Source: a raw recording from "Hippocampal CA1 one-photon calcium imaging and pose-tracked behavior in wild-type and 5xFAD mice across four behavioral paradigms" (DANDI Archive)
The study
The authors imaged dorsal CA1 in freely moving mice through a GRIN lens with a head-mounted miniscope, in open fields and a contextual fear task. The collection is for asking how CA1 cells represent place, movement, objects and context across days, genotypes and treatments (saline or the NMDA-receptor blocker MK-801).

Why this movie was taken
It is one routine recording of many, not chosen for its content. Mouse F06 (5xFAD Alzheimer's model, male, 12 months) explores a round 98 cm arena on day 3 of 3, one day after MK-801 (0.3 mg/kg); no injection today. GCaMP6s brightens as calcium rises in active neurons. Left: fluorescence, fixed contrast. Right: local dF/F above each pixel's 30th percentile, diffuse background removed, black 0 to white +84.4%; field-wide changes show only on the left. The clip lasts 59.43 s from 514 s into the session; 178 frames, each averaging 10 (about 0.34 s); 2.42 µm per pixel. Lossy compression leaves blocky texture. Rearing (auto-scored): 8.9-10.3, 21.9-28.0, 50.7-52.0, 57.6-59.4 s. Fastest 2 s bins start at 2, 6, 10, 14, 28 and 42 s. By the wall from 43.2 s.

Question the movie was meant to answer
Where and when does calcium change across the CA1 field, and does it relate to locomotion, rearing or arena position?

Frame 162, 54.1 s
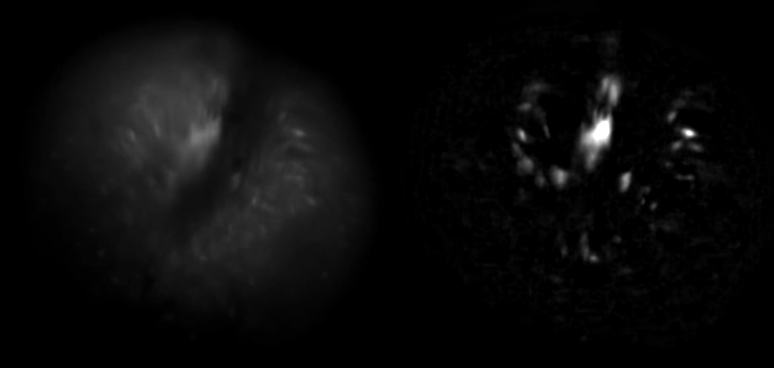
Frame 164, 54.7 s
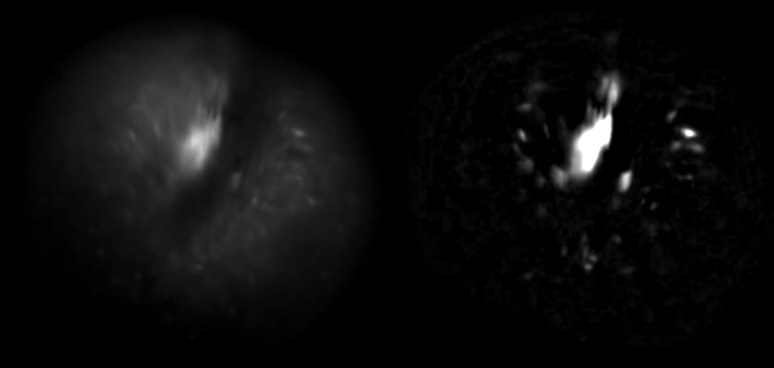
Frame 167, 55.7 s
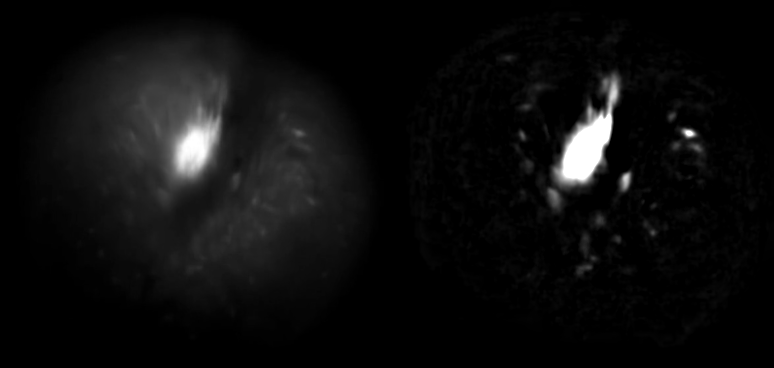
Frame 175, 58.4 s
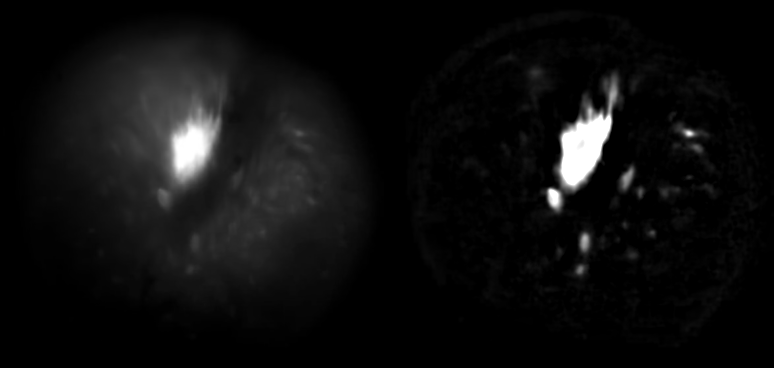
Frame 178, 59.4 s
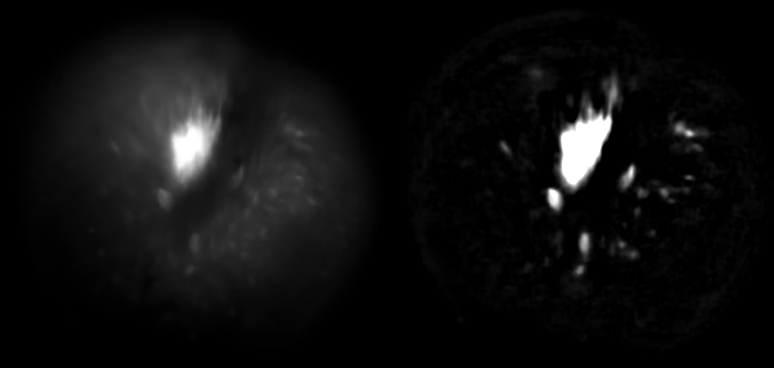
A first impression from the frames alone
Abrupt, confined calcium surge that enlarges within seconds and then holds a plateau. Seen: a core of a few cells' width exceeds the display limit by 54.1 s, reaches about 130 µm long by 54.7 s and widens until about 56.7 s. It then stays high to the end, while most cells across the band do not join. Raw fluorescence rises too, so this is not only a dF/F effect. Inference: near-synchronous, sustained firing of overlapping cells and dendrites. A confined plateau is unlike ordinary sparse CA1 coding, and no fast run or rear coincides with its onset. Local disinhibition in amyloid tissue, a calcium wave linked to viral indicator expression, or a mixed neuron-astrocyte event all remain possible.

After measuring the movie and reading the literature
A patch of hippocampus lights up and spreads
In one Alzheimer's-model mouse, a patch of hippocampus about 100 by 160 micrometres flared to more than four times its resting brightness within about three seconds, and nearly the same patch had flared in a recording two days earlier; this looks most like abnormal calcium waves reported after viral delivery of the calcium sensor, but the cause was not tested.

What cannot be tested here comes first: no titre, promoter, histology or field potential, so the cause is inferred. What is seen are three confined calcium surges in one 5xFAD mouse, two in this clip and one on day 1, and none that is clear in the four other mice.

The flagged surge is real. From about 53 s striated bundles beside the dark band brighten and neighbouring tissue joins within three seconds. Raw core brightness rises more than fourfold while the opposite bank stays flat and nearly still. Spread is visible before any display clipping (half-peak area 2,220 to 6,369 µm², centroid about 20 µm/s), yet one fixed pattern explains 97% of that rise, so this is largely near-synchronous brightening with modest spread. The plateau is partly clipping; an unclipped ring holds most of its height for the last seconds of the clip. One-photon blur and 10-frame averaging can widen the patch and hide fast order, but could not create the rise.

The same patch ignited on day 1, before the only injection in the record. Its map matches the day-3 event at 0.94, against at most 0.43 in 19 other windows. That event decays in about 11 s with little depression after it. The earlier surge in this clip creeps along the same bank at 15-27 µm/s but overlaps the later one little.

Other mice: F01 (5xFAD) has an unclassifiable surge at the cropped lens edge. F08 (5xFAD) and two wild types show none; planted surges as bright as baseline are detected, but half-strength ones are missed in three of the four mice. One minute per animal cannot establish a genotype effect.

The nearest known result is the AAV-GCaMP 'microwave': confined, plateau-like, 5-25 µm/s, titre-dependent, in wild-type and APP/PS1 CA1. This mouse had AAV-DJ-CAG-GCaMP6s at a similar titre, and the surges start in the brightest few per cent of the field. Against it are the untested promoter, a smaller half-peak width, swelling in place in two of three events, and clear events in only one of five mice. I put it at about 60%, with amyloid-related excitability at 20% and a focal discharge or depolarization at 10%.

No paper found describes surges in this dataset. What is left as new is a probable case under another promoter and microscope, re-igniting one patch two days apart. Until the cause is known, these epochs should be flagged when place or synchrony is measured in this mouse. The deciding test is a count over all sessions by genotype and expression.

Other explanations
1. Amyloid-related local hyperexcitability, alone or lowering the threshold for microwaves, about 20%. For: clear in 1 of 3 5xFAD mice, unclassified in another, 0 of 2 WT. Against: absent from F08; microwaves are published in WT and in 3/6 APP/PS1 mice. Plaque map and matched WT needed; not available.
2. Focal epileptiform discharge or local spreading depolarization, about 10%. For: abrupt onset, near-concentric swelling in 2 of 3 events (the microwave paper uses absence of concentric expansion to exclude spreading depolarization). Against: the front stalls; opposite bank not recruited; little depression afterwards. Day-1 core is 69.8 before and 66.1 after, opposite bank 53.7 and 49.1, frame-to-frame variation 1.46 and 1.50. The earlier day-3 site does fall from 70.9 to 63.8, a mild fall that goes against that. No LFP; rhythms above about 1.5 Hz are invisible at 3 frames/s.
3. Astrocytic or mixed event, about 5%. CAG is not neuron-restricted (established). Against: striated bundles and compact cells light up. Cell type untested.
4. Ordinary population or place-related burst, about 3%. Against: amplitude and ordered recruitment; wall on day 3, centre zone on day 1.
5. Movement, focus, averaging or display artefact, about 2%. Opposite-bank shift is at most 0.35 px. One-photon summing of overlapping depths and light scatter do widen the patch and could hide separate cells; 10-frame averaging hides sub-0.34 s order; neither makes a fourfold raw rise or a return to the same patch.
MK-801 is excluded only as a necessary cause: 1 of 3 events preceded it.

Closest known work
Nearest: PMC11265795 (opened), aberrant hippocampal Ca2+ microwaves after AAV GCaMP6/7 or R-CaMP. Same: CA1, AAV GCaMP6s near 1e13 vg/mL, confined, slow, plateau-like, also in an amyloid model (3/6). Differs: synapsin promoter, two-photon, travelling across the field. Left as new: only a probable case with CAG, a miniscope, freely moving 5xFAD, and re-ignition of one patch two days apart.
PMC9723144 (opened in passages): APP/PS1 miniscope CA1 hyperactivity and excess synchrony with theta; no confined surges in the passages read.
PMC12405281 (opened in passages): 5xFAD one-photon CA1 with LFP; network-spike differences; no such surges in the passages read.
PMC10998915 (not opened, opening seen): viral GCaMP6s in dentate gyrus induces seizures; different region.

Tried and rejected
- Clipping as the source of growth: rejected, growth is present in unclipped frames, though modest relative to a fixed pattern.
- dF/F-only effect: rejected, raw core 60 to about 250.
- MK-801 as necessary: rejected, one event on day 1.
- First whole-field detector flagged F29 and F08; at threshold 0.3 these go when the lens rim is excluded, at 0.2 F08 keeps 6 frames.
- Plane-wave speeds of 106 µm/s (R² 0.63) and 78 µm/s (R² 0.46) for the later and day-1 events: outside the published range, set aside because of poor fit and clipping, not disproved.
- A run or rear as trigger: none at the later onset; day 1 has small steps near a rear at 17.3-17.8 s before the main rise. Three onsets are too few to test.

